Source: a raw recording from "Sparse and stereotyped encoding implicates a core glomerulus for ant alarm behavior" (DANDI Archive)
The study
The authors image odour-evoked calcium signals in the antennal lobe, the brain's first smell centre, of living clonal raider ants (Ooceraea biroi). They ask how alarm pheromones are represented across its glomeruli and how alike this is between individuals.

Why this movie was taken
It is one of many recordings, from the unilateral alarm pheromone set, in which each ant gets alarm pheromones, with general odorants and paraffin oil (negative control) also tested in the collection. It was not chosen for what it shows. Here a worker 92-99 days into adulthood gets 12% 4-methyl-3-hexanol, an alarm pheromone, from 2.3 to 7.3 s. GCaMP6s (ObirOrco-QF2, 15xQUAS-GCaMP6s) in olfactory sensory neuron axons brightens as calcium rises. Two-photon, right antennal lobe, lateral up, anterior right (may be rotated or mirrored). Left panel: fluorescence, dim planes brightened. Right panel: rise over the first two volumes, black 0% or less, white +156%; falls are not shown, and movement or depth drift can cause speckle, patches or bright edges. Maximum projection of 8 of 33 planes (35-140 µm deep), so depth is lost; sideways movement corrected per plane, bleaching not. 40 volumes, about 1.2 s apart, 0 to 47.18 s; 0.385 µm per pixel.

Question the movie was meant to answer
Does calcium in the sensory axons change with this odour, and if so where, when and for how long?

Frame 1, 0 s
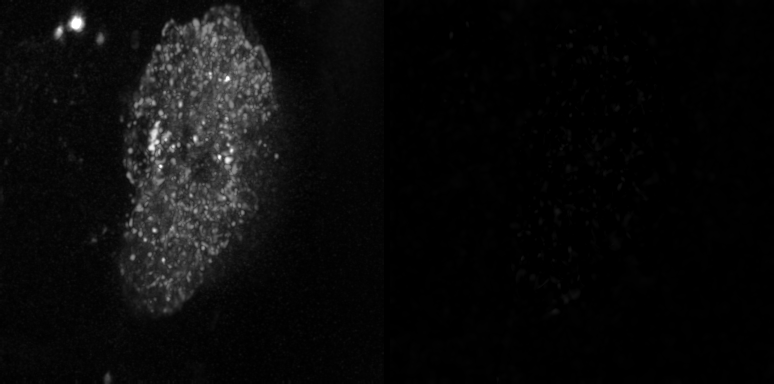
The axon terminals of the ant's olfactory sensory neurons are at rest here, before any odour arrives. These neurons have their cell bodies in the antenna and send axons into the antennal lobe. As known from other work, neurons expressing the same odorant receptor generally converge on the same glomerulus, and a clonal raider ant has roughly 500 glomeruli. There the axons synapse onto projection neurons and local interneurons. Odorant binding opens receptor channels that contain Orco, the neuron fires, and calcium enters the terminals through voltage-gated channels and triggers transmitter release. GCaMP6s reports that presynaptic calcium, so this is the lobe's sensory input, not its output.

Resting GCaMP6s fluorescence fills the elongated lobe, densely speckled throughout, probably by axon swellings and terminals. The brightest clusters, midway along it, could reflect dense axons, high expression or higher resting calcium, so brightness alone does not mean activity. The rise map holds only faint scattered flecks, as it must, since this volume is part of its own baseline.

At 2.3 s, 4-methyl-3-hexanol will test whether the alarm pheromone recruits a few glomeruli or many, and how long their calcium stays high. With planes projected together, overlapping glomeruli will be hard to separate.

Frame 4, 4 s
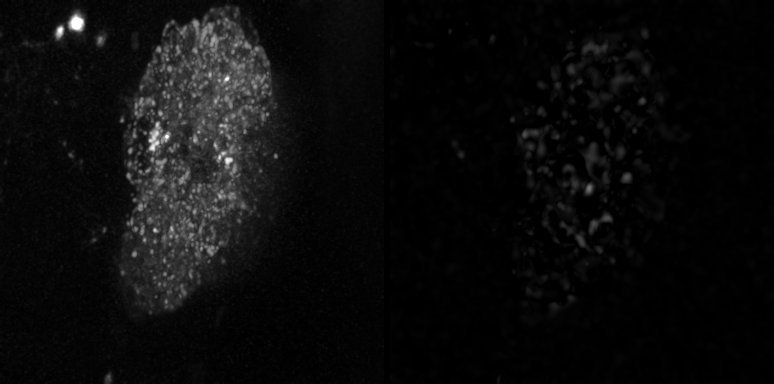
The axon terminals show no clear odour response yet, about a second into the 4-methyl-3-hexanol pulse. Weak, scattered rises replaced the near-empty map just as the pulse began, so the timing fits calcium entry. The pattern fits less well: many small flecks and crescents spread along the whole lobe, and most change position or shape between the first two odour volumes. Neurons sharing a receptor should instead raise calcium together, in a compact patch that stays in one glomerulus and grows.

The ant's brain probably shifted in depth, bringing different axon swellings into the imaged planes. Faint rises also appear around bright structures outside the lobe, and the resting texture along the lobe's edges changes slightly. A few rounder spots near mid-lobe brightened further in this volume and could be early activation of individual glomeruli hidden in the speckle. If so, they should stay in place and strengthen while the odour lasts, then fade after 7.3 s.

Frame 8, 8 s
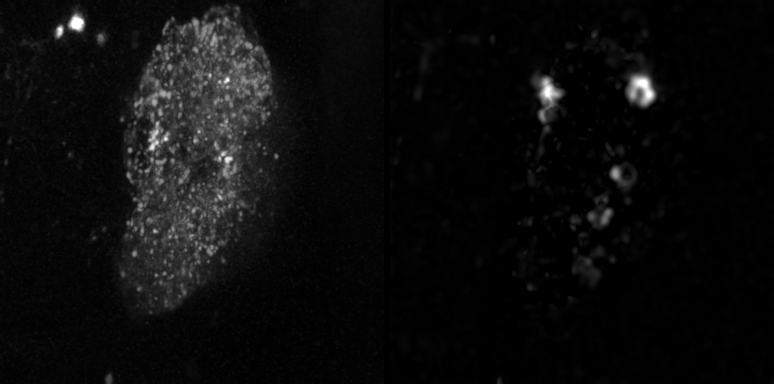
The axon terminals now show a convincing odour response in a small subset of glomeruli. Calcium first rises in a compact patch at the posterior edge of the lateral half by 6 s, and it persists and strengthens. A small mid-lobe ring is visible by 7 s. A larger ring at the anterior edge is faint at 7 s and abruptly matches the posterior patch at 8 s, when a notched spot and a fainter round patch also appear toward the medial end. Rises this compact, fixed and growing, against mostly quiet lobe, fit axons sharing a receptor firing together.

The strongest calcium comes just after the nominal odour end, probably because the odour reaches and leaves the antenna late and GCaMP6s lags calcium. In other insects sensory axons often fill the glomerular rim, which could explain the rings.

Most of the lobe's scattered flecks, and broad mid-lobe rises at 5-6 s, have faded, supporting depth drift. The early round spots weakened, so they were probably not activation, although one weak ring formed around such a spot.

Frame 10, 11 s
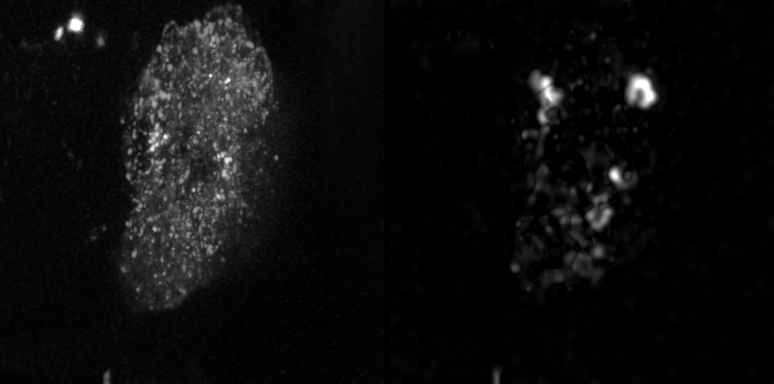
The axon terminals in the two lateral glomerular sites keep their calcium high almost 4 s after the nominal odour end. The anterior ring was strongest at 10 s and is still bright at 11 s, while the posterior patch and the weaker mid-lobe ring dim at 10 s and recover at 11 s in nearly their former shapes. A dip and return within two volumes is more likely the brain moving in depth than the axons pausing and firing again, so the real decay cannot yet be read from any one volume.

Such persistence probably combines odour lingering at the antenna, continued sensory firing, and the slow decay of GCaMP6s; this movie cannot separate them.

Toward the medial end, the axons at one notched spot hold their rise, so it probably marks a responding glomerulus. A rounder patch beyond it, faint at 8 s, reaches about +36% at 10 s. It is about 11 µm across, close to the anterior ring in size, and it grows just when the resting texture most resembles the start and the flecks are nearly gone, so it is probably another, weakly responding glomerulus. At 11 s weak flecks spread over the medial half and blur its outline; those look more like drift than late recruitment of many glomeruli.

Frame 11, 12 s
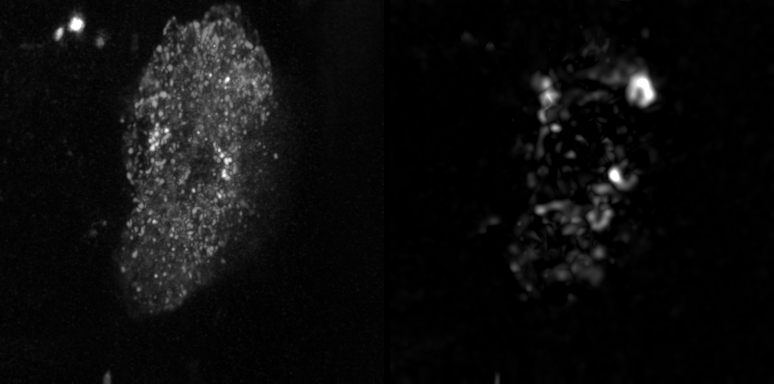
The sensory axons in the anterior glomerular ring keep their calcium high nearly 5 s after the nominal odour end, with almost the same brightness and notched outline as at 11 s. The mid-lobe ring stays in place and brightens on its posterior side, and the notched spot medial to it holds its shape, which strengthens the case that each marks a responding glomerulus. The axons in the posterior patch dim clearly, which could be the start of their decay, but this patch also dipped at 10 s and recovered, so one volume cannot show that it recovers faster than the others.

A new shift in depth is likely. Weak streaks and flecks appear together along the lateral edge, across the previously quiet centre and even outside the lobe, while the resting texture changes. Axons of one receptor type would not light up in such scattered slivers, so this is probably not late recruitment by the pheromone, and the mid-lobe brightening may be partly drift too.

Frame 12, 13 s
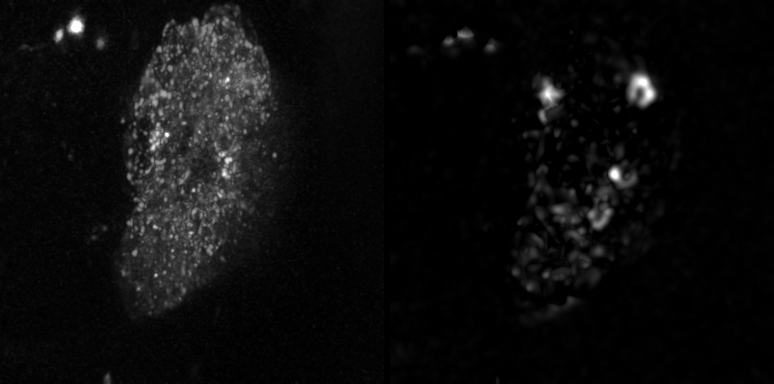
The sensory axons at the four brightest sites still hold raised calcium nearly 6 s after the nominal odour end. Those in the posterior patch brighten again into a compact, star-shaped spot, so their dimming at 12 s was not the start of a decay. A second dip and recovery in the same place fits the brain rocking in depth better than axons repeatedly stopping and restarting. The fainter round medial patch is dimming and is hard to separate from the flecks around it.

The anterior ring dims slightly, no more than it has fluctuated before. The posterior side of the mid-lobe ring stays bright and the medial notched spot keeps its shape, although the lateral streaks seen at 12 s have nearly vanished. Their stability through this shift strengthens the case for real glomerular responses.

Movement is again evident: rises cap the bright structures outside the lobe and line its medial border. The changing flecks across the medial half are therefore probably drift too, not late recruitment.

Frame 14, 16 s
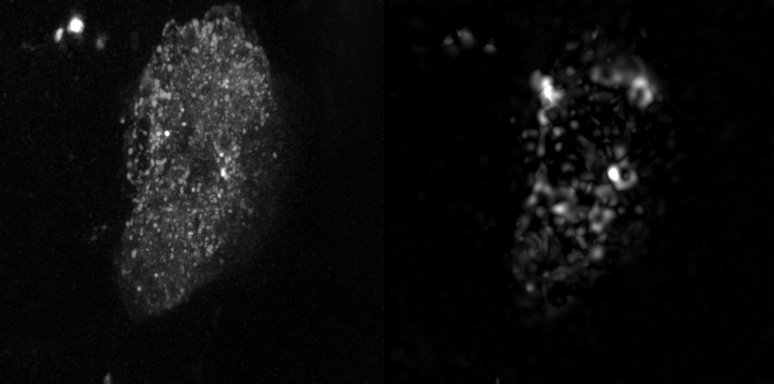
The axons in the anterior glomerular ring are losing signal. The ring fades step by step from 13 to 16 s, the first steady decline at this site, which would fit calcium clearing from the terminals almost 9 s after the nominal odour end. The axons in the posterior patch and mid-lobe ring do not decline with it, so either receptor types recover at different rates or depth drift is shifting them differently.

Drift probably contributes. As the ring fades, a diffuse, uneven rise grows just lateral and posterior to it, flecks multiply through the formerly quiet centre, and the resting texture changes, with the posterior mid-lobe cluster dimming. The posterior side of the mid-lobe ring is now one of the brightest points in the lobe itself. It was inconspicuous at rest and brightened from 7 s, joined to the ring, so odour-driven calcium probably contributes, with depth changing how much of it is seen. The medial notched spot is losing its outline among the flecks. The new rise beside the anterior ring could be late recruitment of neighbouring glomeruli, but its timing argues against that.

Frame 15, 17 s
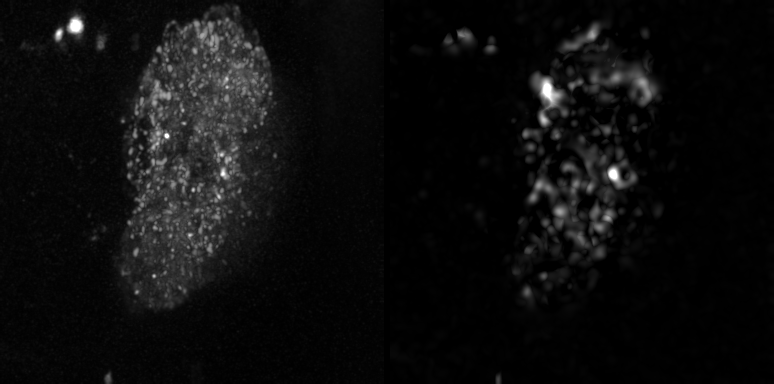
The axons in the anterior glomerular ring lose more signal, while those in the posterior patch and on the posterior side of the mid-lobe ring stay bright almost 10 s after the nominal odour end. Uneven recovery is possible, because receptor types could differ in how long they keep firing. Yet the anterior ring keeps its outline as it dims and the diffuse rise beside it persists in a more broken form, so calcium clearing and loss of focus look alike here.

Depth drift has clearly increased. A new streak runs along the lateral edge, much as at 12 s, small crescents appear across the formerly quiet centre, and the resting texture at the medial end smooths out, so different axon swellings are probably being imaged. The medial notched spot has broken up among these flecks, so its recovery can no longer be followed. A weak ring just medial to the posterior patch is clearer, but one appearing during such drift is not good evidence of a newly recruited glomerulus.

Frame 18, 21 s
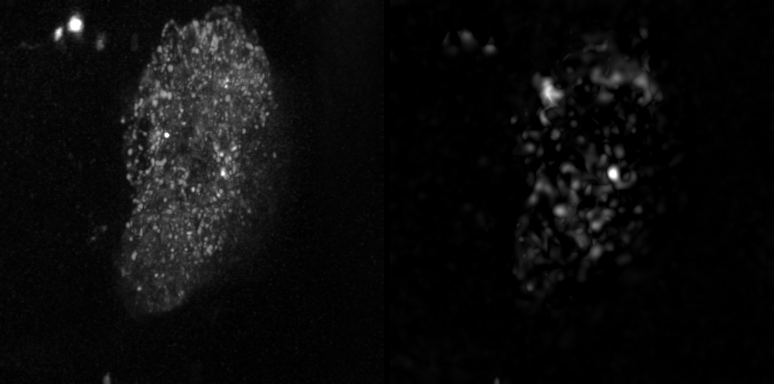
The sensory axons now appear to be recovering at all three lateral and mid-lobe sites, over 13 s after the nominal odour end. Axons in the posterior patch still hold strong signal at 18 s, then dim at 19 and 21 s while keeping their place, the first decline here to run over successive volumes. The anterior ring loses most of its outline, and the arc of the mid-lobe ring fades. Parallel dimming fits calcium clearing from the terminals as firing subsides, though bleaching and drift could add to it.

The posterior spot of the mid-lobe ring stays saturated on the rise map while its own arc fades. Axons of one receptor type should recover together, so the ceiling of the map may hide a decline in the spot, or the present depth may favour its terminals. It was inconspicuous at rest and rose with the odour, so drift alone is a poor explanation.

The lateral streak has mostly gone and the flecks weaken, so drift may be partly reversing. The uneven rise beside the anterior ring persists, its origin still unresolved.

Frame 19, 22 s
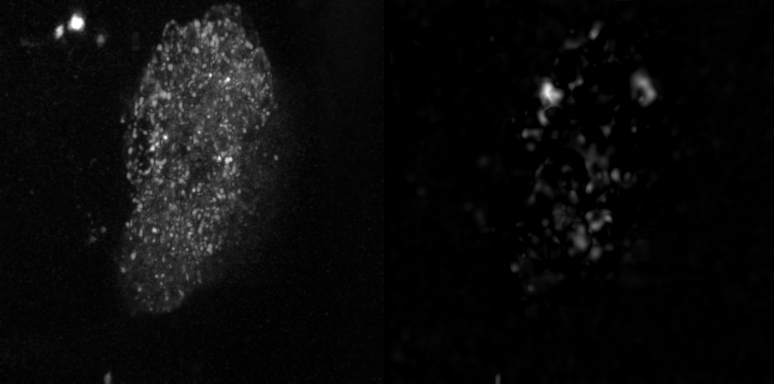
The sensory axons in both lateral glomeruli still hold raised calcium nearly 15 s after the nominal odour end. In one volume the anterior site regains its compact ring shape and the posterior patch keeps its star shape and brightens slightly. The caps on the structures outside the lobe vanish, most flecks clear and the resting texture resembles that at 11 s, so the brain has moved back toward an earlier depth.

Comparing those two volumes largely separates drift from decay. The anterior ring stands at about +53%, against about +145% at 11 s, so its axons have really recovered in large part and lost focus explains only some of the fading. The posterior patch has fallen less, to about +110% from +133%. The mid-lobe spot drops to about +45% and its arc is barely visible, so calcium is probably falling there too, although depth affects this spot strongly. The medial notched spot stands out again at about +42%, supporting a weaker but lasting response.

The diffuse rise beside the anterior ring disappears together with the flecks, which argues against late recruitment of neighbouring glomeruli.

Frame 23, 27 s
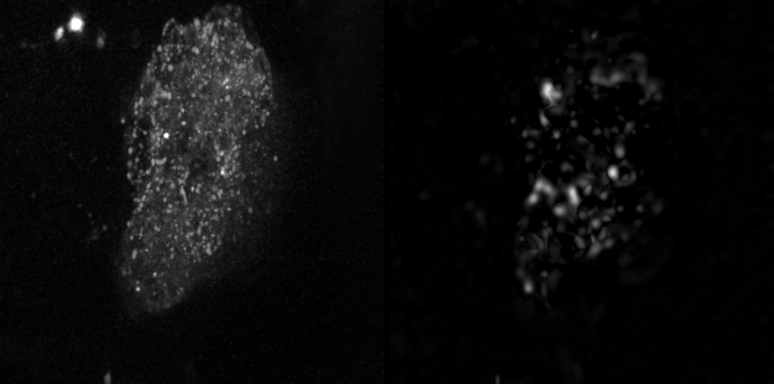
The sensory axons in the posterior patch still hold strongly raised calcium almost 20 s after the nominal odour end. They keep their star shape, dipping at 24 s and recovering by 27 s. At 23 s, when flecks are few and the depth is close to that of early volumes, the axons of the anterior ring (about +45%) and the medial notched spot (about +34%) also remain raised, though well below their peaks. That volume is the best evidence that the response outlasts the pulse at several glomeruli.

Drift then returns. The anterior ring breaks up by 27 s as the diffuse rise beside it reappears, just as at 16 s. That repeated exchange fits the brain rocking between two depths, on top of a declining ring, better than neighbours activating late. The mid-lobe spot brightens again with the drift, but only to about +106%, below its saturated level at 21 s, when the resting texture was similarly displaced, so calcium there is probably falling. Broad patches medial to the quiet centre grow at 25-27 s, but elongated structures also enter the resting image there, so these are probably different axons coming into the imaged planes, not delayed odour activation.

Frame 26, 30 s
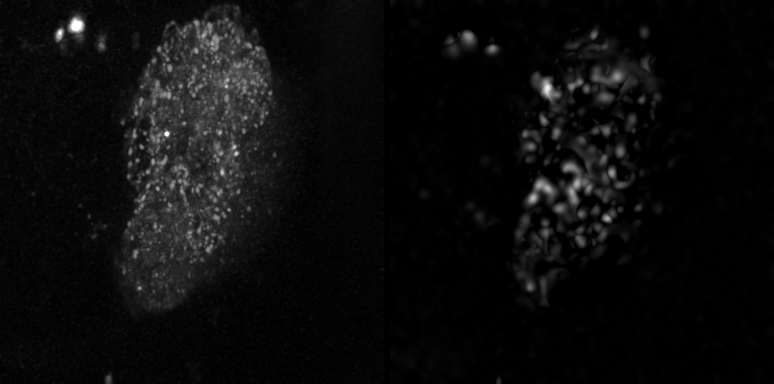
The axons in the posterior patch still show a strong rise about 23 s after the nominal odour end, but they no longer give a clean measure of recovery. The patch peaks at 28-29 s, stretches, and its posterolateral lobe returns, then both dim at 30 s. The same lobe was bright at 11 s and from 15 to 17 s, so it is a fixed neighbouring site that comes and goes with depth, perhaps part of this glomerulus or the next. The anterior ring has not returned, and its recovery cannot be judged here.

Drift now dominates. Caps on the structures outside the lobe come, go and return within three volumes, while flecks fill the formerly quiet centre. An arc strengthens around a dark gap in the mid-lobe texture beside the broad patches, more likely axons entering the imaged planes than pheromone-driven firing so long after the pulse.

The mid-lobe spot fades to about +65% by 30 s although drift is at its greatest. At a similar displacement it was saturated near 17 s, so this fits calcium clearing from the terminals, with uncertain depth still a caution.

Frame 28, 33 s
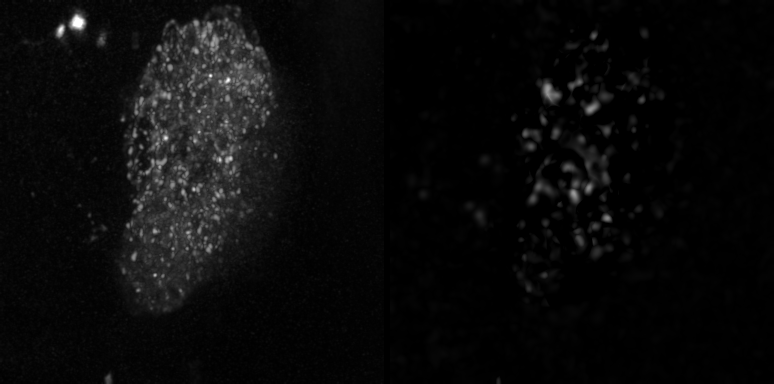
The axons in the posterior patch still hold raised calcium about 25 s after the nominal odour end, now more weakly. The recurring posterolateral lobe has largely faded by 31 s, leaving a compact shape near the original outline. The patch then dims at 33 s, which fits calcium slowly clearing, but bleaching or focus could do the same.

The caps outside the lobe vanish and the flecks thin out, much as at 22 s, so the drift has partly reversed to a resting texture close to that volume. This time the anterior ring does not come back as the diffuse rise beside it breaks up, staying near +12% against about +53% at 22 s, and the mid-lobe spot has disappeared. The axons at both sites have therefore probably recovered, ahead of those of the posterior patch. That remains uncertain, because new bright points in the resting lobe show that the imaged depth is not fully restored.

The broad patches and arc near mid-lobe weaken along with the flecks, as expected of drift rather than late pheromone-driven firing.

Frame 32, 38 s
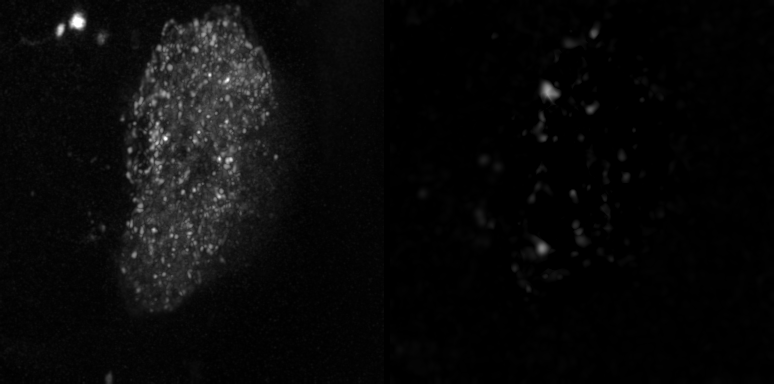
The axons in the posterior patch still show a raised signal about 30 s after the nominal odour end, standing out against a much quieter lobe. The patch stays compact in one place, dims at 36 s and recovers by 38 s as a streak reappears at the lateral edge, so depth probably sets much of its brightness. Such persistence is longer than GCaMP6s decay alone would normally give, so lingering odour or continued firing may contribute, although a depth offset could inflate it.

The flecks and broad mid-lobe patches largely fade by 38 s, leaving a map sparser than at 22-23 s. The anterior ring was still visible then and is absent now, which strengthens the case that its axons recovered sooner. Bleaching is unlikely to hide much, because resting fluorescence at the ring is down about as far as the lobe as a whole, by 14-16%.

A compact spot near the posterior medial end appears by 36 s and brightens at 38 s. Appearing this late, after shifting flecks there, it is more likely drift than new recruitment, but its cause is not shown.

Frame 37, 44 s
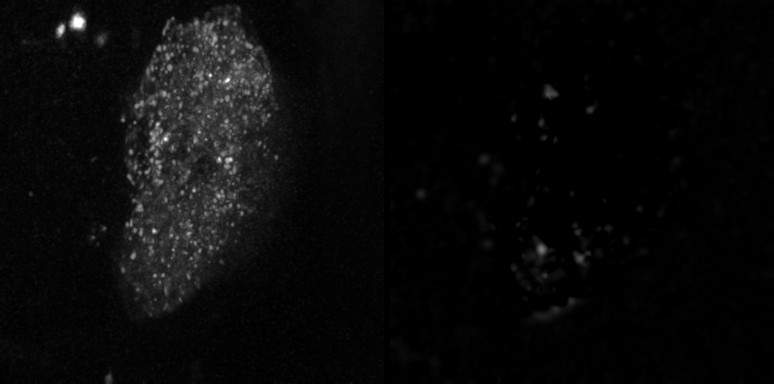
The axons in the posterior patch probably keep only a weak calcium rise, almost 37 s after the nominal odour end. The patch falls sharply at 39 s, brightens and elongates at 40 s, dims at 41 s, brightens at 42 s, then shrinks to a faint, compact remnant at 44 s. Its peaks coincide with a streak along the lateral edge, so the swings are more likely depth shifts than repeated firing.

In the sparser volumes at 39 and 44 s, the patch is much weaker than at 22-23 s, about +25% against about +100%, which fits slow recovery of its axons, with bleaching perhaps contributing. The anterior ring stays absent in both, as expected if its axons recovered sooner.

The late spot near the medial end holds its place and nearly the same brightness through the swings that change the posterior patch threefold. Flickering depth alone explains that poorly. A slow displacement of the tissue or spontaneous calcium in a few axons could, and so long after the pulse there is little reason to call it an odour response.

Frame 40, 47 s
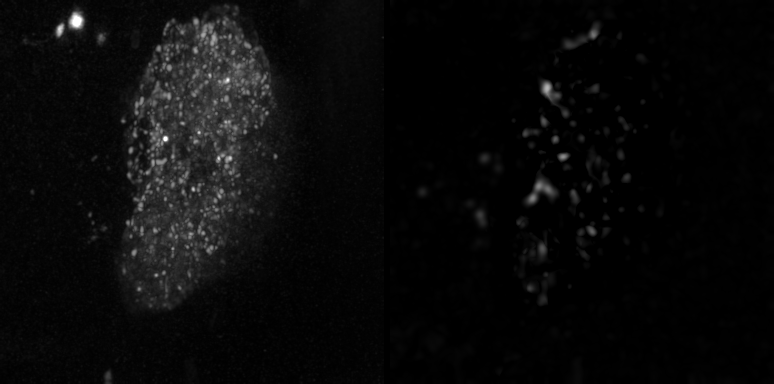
The sensory axons show no convincing new odour response as the recording ends, 40 s after the nominal odour end. The posterior patch stays weak at 45-46 s, which fits slow recovery of its axons, then abruptly brightens and elongates at 47 s. In that same volume a forked rise appears farther medially along the posterior edge and a streak lines the lateral edge, after flecks had filled the formerly quiet centre. Such simultaneous, irregular changes, with resting swellings shifting in brightness, fit depth drift better than renewed firing. The late medial spot dims and stretches but is still there, its origin unresolved.

Overall, calcium rose in a few glomeruli from about 6 s, most clearly at two lateral sites and a mid-lobe ring, and outlasted the pulse by at least 15 s. The anterior and mid-lobe axons probably recovered before the posterior ones, but drift and bleaching hide exact endpoints. Without the paraffin oil trial here, this movie alone cannot prove the response was specific to the pheromone.

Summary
Each olfactory sensory neuron sends odour signals from the antenna to the antennal lobe. Axons sharing a receptor generally converge on one glomerulus, where firing admits the calcium that triggers transmitter release, reported here by GCaMP6s. At rest (0 s) the lobe showed only textured baseline fluorescence.

During 4-methyl-3-hexanol (2.3-7.3 s), early flecks were mostly drift. Axons at a posterior lateral site raised calcium by 6 s, those of a mid-lobe ring by 7 s, and those at an anterior lateral site sharply at 8 s. A medial notched spot and a faint round patch (10 s) responded more weakly, while most of the lobe stayed quiet. Calcium stayed high at 12 s. Depth drift then blurred the anterior ring. At 22 s, with the tissue near its depth at 11 s, the ring was back in outline but at about +53% instead of about +145%, so its axons had partly recovered. By 33-38 s the anterior and mid-lobe rises were gone, while the posterior patch persisted, weak by 44 s. Broad patches around 30 s and the irregular rises at 47 s were probably drift.

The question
Partly answered. Calcium in the sensory axons very probably rises with this odour, in a few compact sites rather than across the lobe, as sparse as reported for related alarm pheromones in this species (PMC11265976). The two lateral sites and the mid-lobe ring are convincing; the notched spot and round patch are less certain. The rise began by about 6 s, peaked around or after the nominal odour end, and outlasted it by at least 15 s. The posterior axons perhaps stayed raised to 38-44 s, but drift and uncorrected bleaching hide the endpoints (30 and 47 s). A second trial of this odour in the same ant again raised the anterior ring and mid-lobe ring strongly, and the posterior patch more weakly. Two other ants also had a strong anterior lateral site. A paraffin oil trial in another ant showed lobe-wide flecks as strong as these, and local rises that began before any odour response here and came and went, so drift alone can make bright spots. The paraffin control for this ant was not seen, and projected planes prevent an exact count of glomeruli.

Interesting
1. The anterior axons seem to recover before the posterior ones: both are bright at 22 s, but only the posterior patch remains at 38 s. Receptors may differ in how long they hold the odorant or keep the neuron firing. Confidence is low: in the same ant's second trial the anterior site outlasted the posterior one at 25-27 s, and the posterior signal swings with depth. Repeated, depth-corrected trials with single-sensillum recordings and measured odour clearance would test it.

2. The anterior and mid-lobe responses form notched rings (12 s), and do so again in the second trial. Active terminals may lie mainly at the glomerular rim, as in some other insects, or the shape could reflect projection or depth offset. The shape is clear, its cause uncertain. Unprojected planes and high-resolution imaging of labelled axons with a synaptic marker would tell.

3. The posterior site rises by 6 s and the mid-lobe ring by 7 s, before the anterior ring's abrupt rise at 8 s; in the second trial the posterior and mid-lobe sites were again ahead of the anterior one. The anterior receptor may be less sensitive, so its neurons fire only once the concentration builds up. It may also be more selective: in the same ant, 6-methyl-5-hepten-2-one strongly raised a site at the posterior position but gave no clear rise at the anterior ring. Confidence is low to moderate. Faster imaging of single planes across a range of concentrations should shift the delay if sensitivity sets it.

